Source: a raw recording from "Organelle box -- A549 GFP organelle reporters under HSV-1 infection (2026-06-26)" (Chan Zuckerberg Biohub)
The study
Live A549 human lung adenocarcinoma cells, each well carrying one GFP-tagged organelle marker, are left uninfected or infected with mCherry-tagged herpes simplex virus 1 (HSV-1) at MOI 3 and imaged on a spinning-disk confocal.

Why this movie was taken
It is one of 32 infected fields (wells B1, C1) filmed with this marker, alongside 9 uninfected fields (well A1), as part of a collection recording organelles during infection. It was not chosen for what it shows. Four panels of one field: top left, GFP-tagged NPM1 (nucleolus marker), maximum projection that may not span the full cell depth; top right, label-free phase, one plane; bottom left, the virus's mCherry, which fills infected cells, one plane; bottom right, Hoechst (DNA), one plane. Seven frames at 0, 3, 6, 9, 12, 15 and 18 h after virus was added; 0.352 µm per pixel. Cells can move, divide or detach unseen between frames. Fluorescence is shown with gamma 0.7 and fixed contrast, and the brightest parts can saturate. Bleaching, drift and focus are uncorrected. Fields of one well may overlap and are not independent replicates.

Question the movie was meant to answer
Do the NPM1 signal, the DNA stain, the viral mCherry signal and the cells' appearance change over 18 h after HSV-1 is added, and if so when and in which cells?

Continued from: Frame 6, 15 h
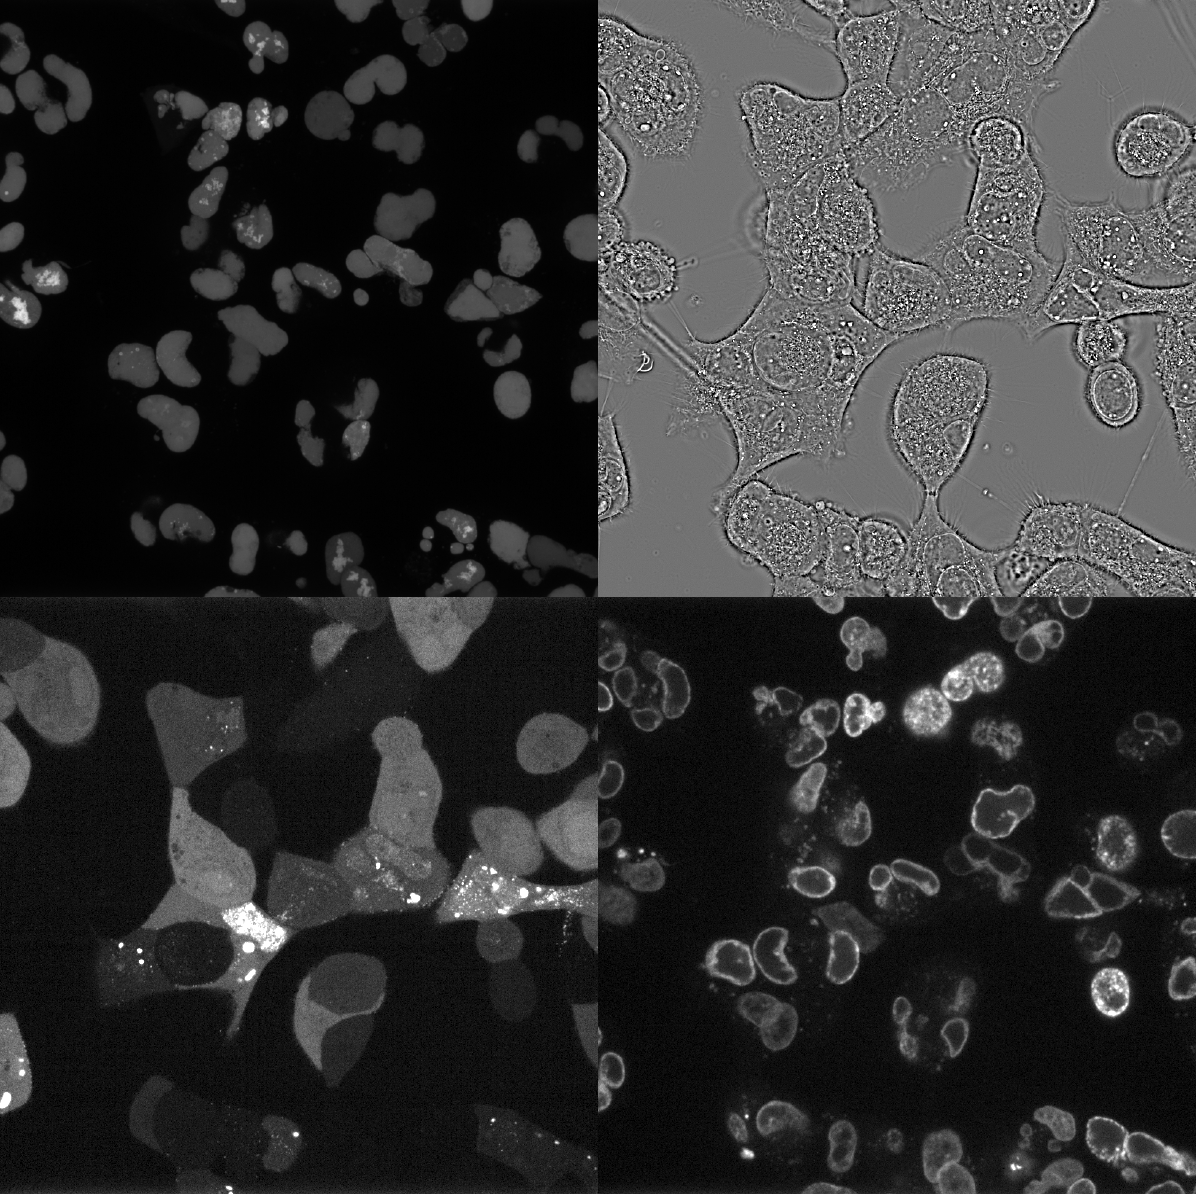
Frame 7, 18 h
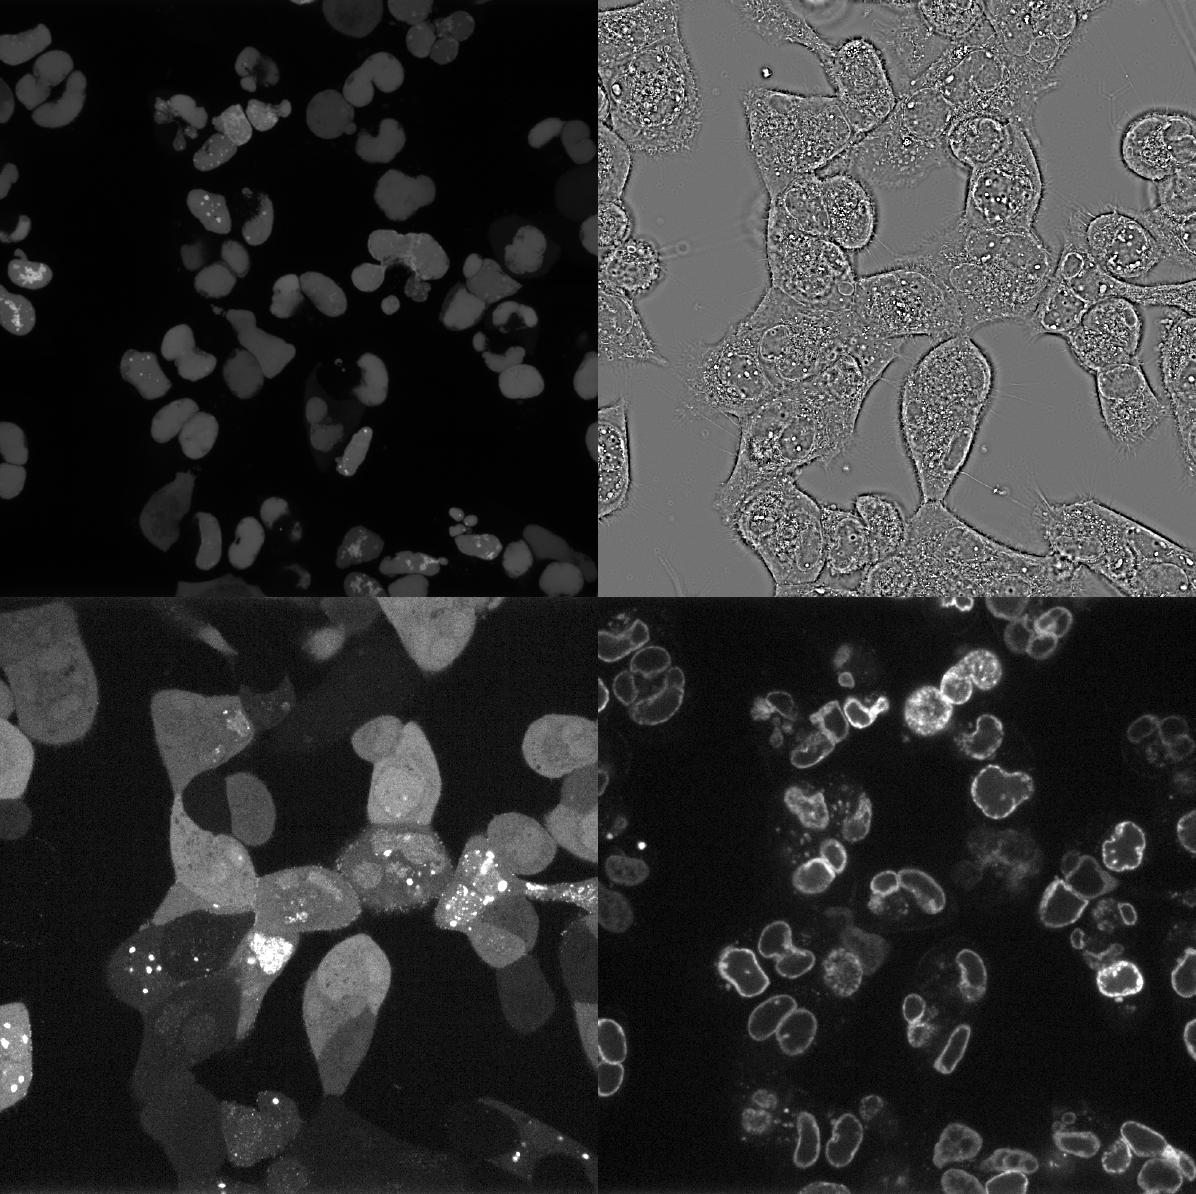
Infection is overtaking late cells without yet destroying the sheet; mCherry now covers about 54% of the field. The pair beside the leading cell, mCherry-negative with nearly even NPM1 at 15 h, now has sharp Hoechst rims and mCherry at about four times background. Its nucleoli had largely dispersed before chromatin moved or the reporter appeared, although that evenness could predate infection. The pair with compact nucleoli follows another course: faint mCherry is now detectable while NPM1 remains in broken, beaded nucleoli. Two mCherry-negative nuclei at the left edge keep branched NPM1 and fairly even Hoechst, so nucleolar loss is not simply a matter of elapsed time.

Viral product also accumulates in cells already infected. The dimmer members of the tethered cluster brighten, and the multinucleate cell beside it gains larger puncta and a fringe of fine ones along its margin, possibly vesicles or virus near the surface; mCherry cannot distinguish them.

NPM1 now fills the cytoplasm of several cells, faintly in the tethered cluster and more strongly in others, including one with only small, speckled DNA bodies. Altered transport or a leaky nuclear envelope could release it. One rounded cell flattens again while its clumped chromatin becomes a thick rim, so rounding is not always terminal.

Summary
HSV-1 expresses and replicates its genome in the nucleus, so its effects should appear in chromatin and nucleoli. At 0 h NPM1 filled bright, branched nucleoli in most cells, though a minority already had nearly even NPM1. By 3 h many nucleoli were looser, before viral mCherry was visible. At 6 h three cells were positive, led by one with two nuclei holding mCherry foci; one of these nuclei had peripheral chromatin and a depleted interior. Expression spread at 9 h, reached many cells by 12 h, then intensified to 18 h. Alongside it, nuclei lost distinct nucleoli and Hoechst collected into rims, as expected if replication compartments displaced host chromatin (PMC6832731), though those compartments were not labelled. HSV-1 UL24 is known to redistribute NPM1 (PMC3019417). The sheet opened into gaps from 6 h, and many cells contracted, probably through weakened adhesion. One cell rounded and fragmented, of uncertain cause, but most persisted. Staggered onset probably reflects different viral doses, cell states or secondary spread.

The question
Yes, all four readouts change. mCherry is absent at 0 and 3 h, then covers about 4, 16, 31, 44 and 54% of the field at 6, 9, 12, 15 and 18 h. NPM1 loosens from 3 h and is nearly even in most nuclei by 12 h. Hoechst rims appear in about one nucleus in eight at 6 h, over half by 12 h and nearly nine in ten by 18 h. Cell-free area grows from almost none to about 30% by 15 h. Two other infected fields follow similar courses. Three uninfected fields show no mCherry, keep solid nucleoli, form few rims and close their gaps, so these changes accompany infection. Nucleoplasmic NPM1 also dims in uninfected cells, so overall dimming is not a viral effect. Limits remain: uninfected fields began sparser, some nuclei were even at the start, and Hoechst is one plane. Two negative left-edge nuclei still keep nucleoli at 18 h.

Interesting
1. Two nuclei in one cytoplasm progressed differently: at 6–9 h one held a few large foci and emptied of chromatin, while the other held dense speckles. Different numbers of founding genomes, or different nuclear states, could explain this. The difference is clear, its cause speculative; viral-genome FISH with ICP8 staining in binucleate cells could test it.

2. Remodelling order varied. Two nuclei had peripheral chromatin while NPM1 was still beaded, one at 9 h before detectable mCherry, and became nearly even 3 h later. A pair instead had nearly even NPM1 at 15 h, with rims and mCherry only by 18 h, while another pair became faintly positive with nucleoli still present. The processes may be separable, though the even pair may have started that way. I am moderately sure; frames every 10–15 minutes, with UL24-null virus and a replication inhibitor, could test it.

3. Clumped chromatin and rims may not form a fixed sequence. One rounded cell's bright Hoechst clumps at 15 h became a thick rim as it flattened by 18 h, but the oval nucleus went from a rim at 9 h to coarse speckles at 12 h, and a cluster of nuclei stayed speckled from 15 to 18 h with little mCherry. These could be stages, alternative responses or different planes. Confidence is low; volumetric imaging with tagged histone and a replication-compartment marker would distinguish them.

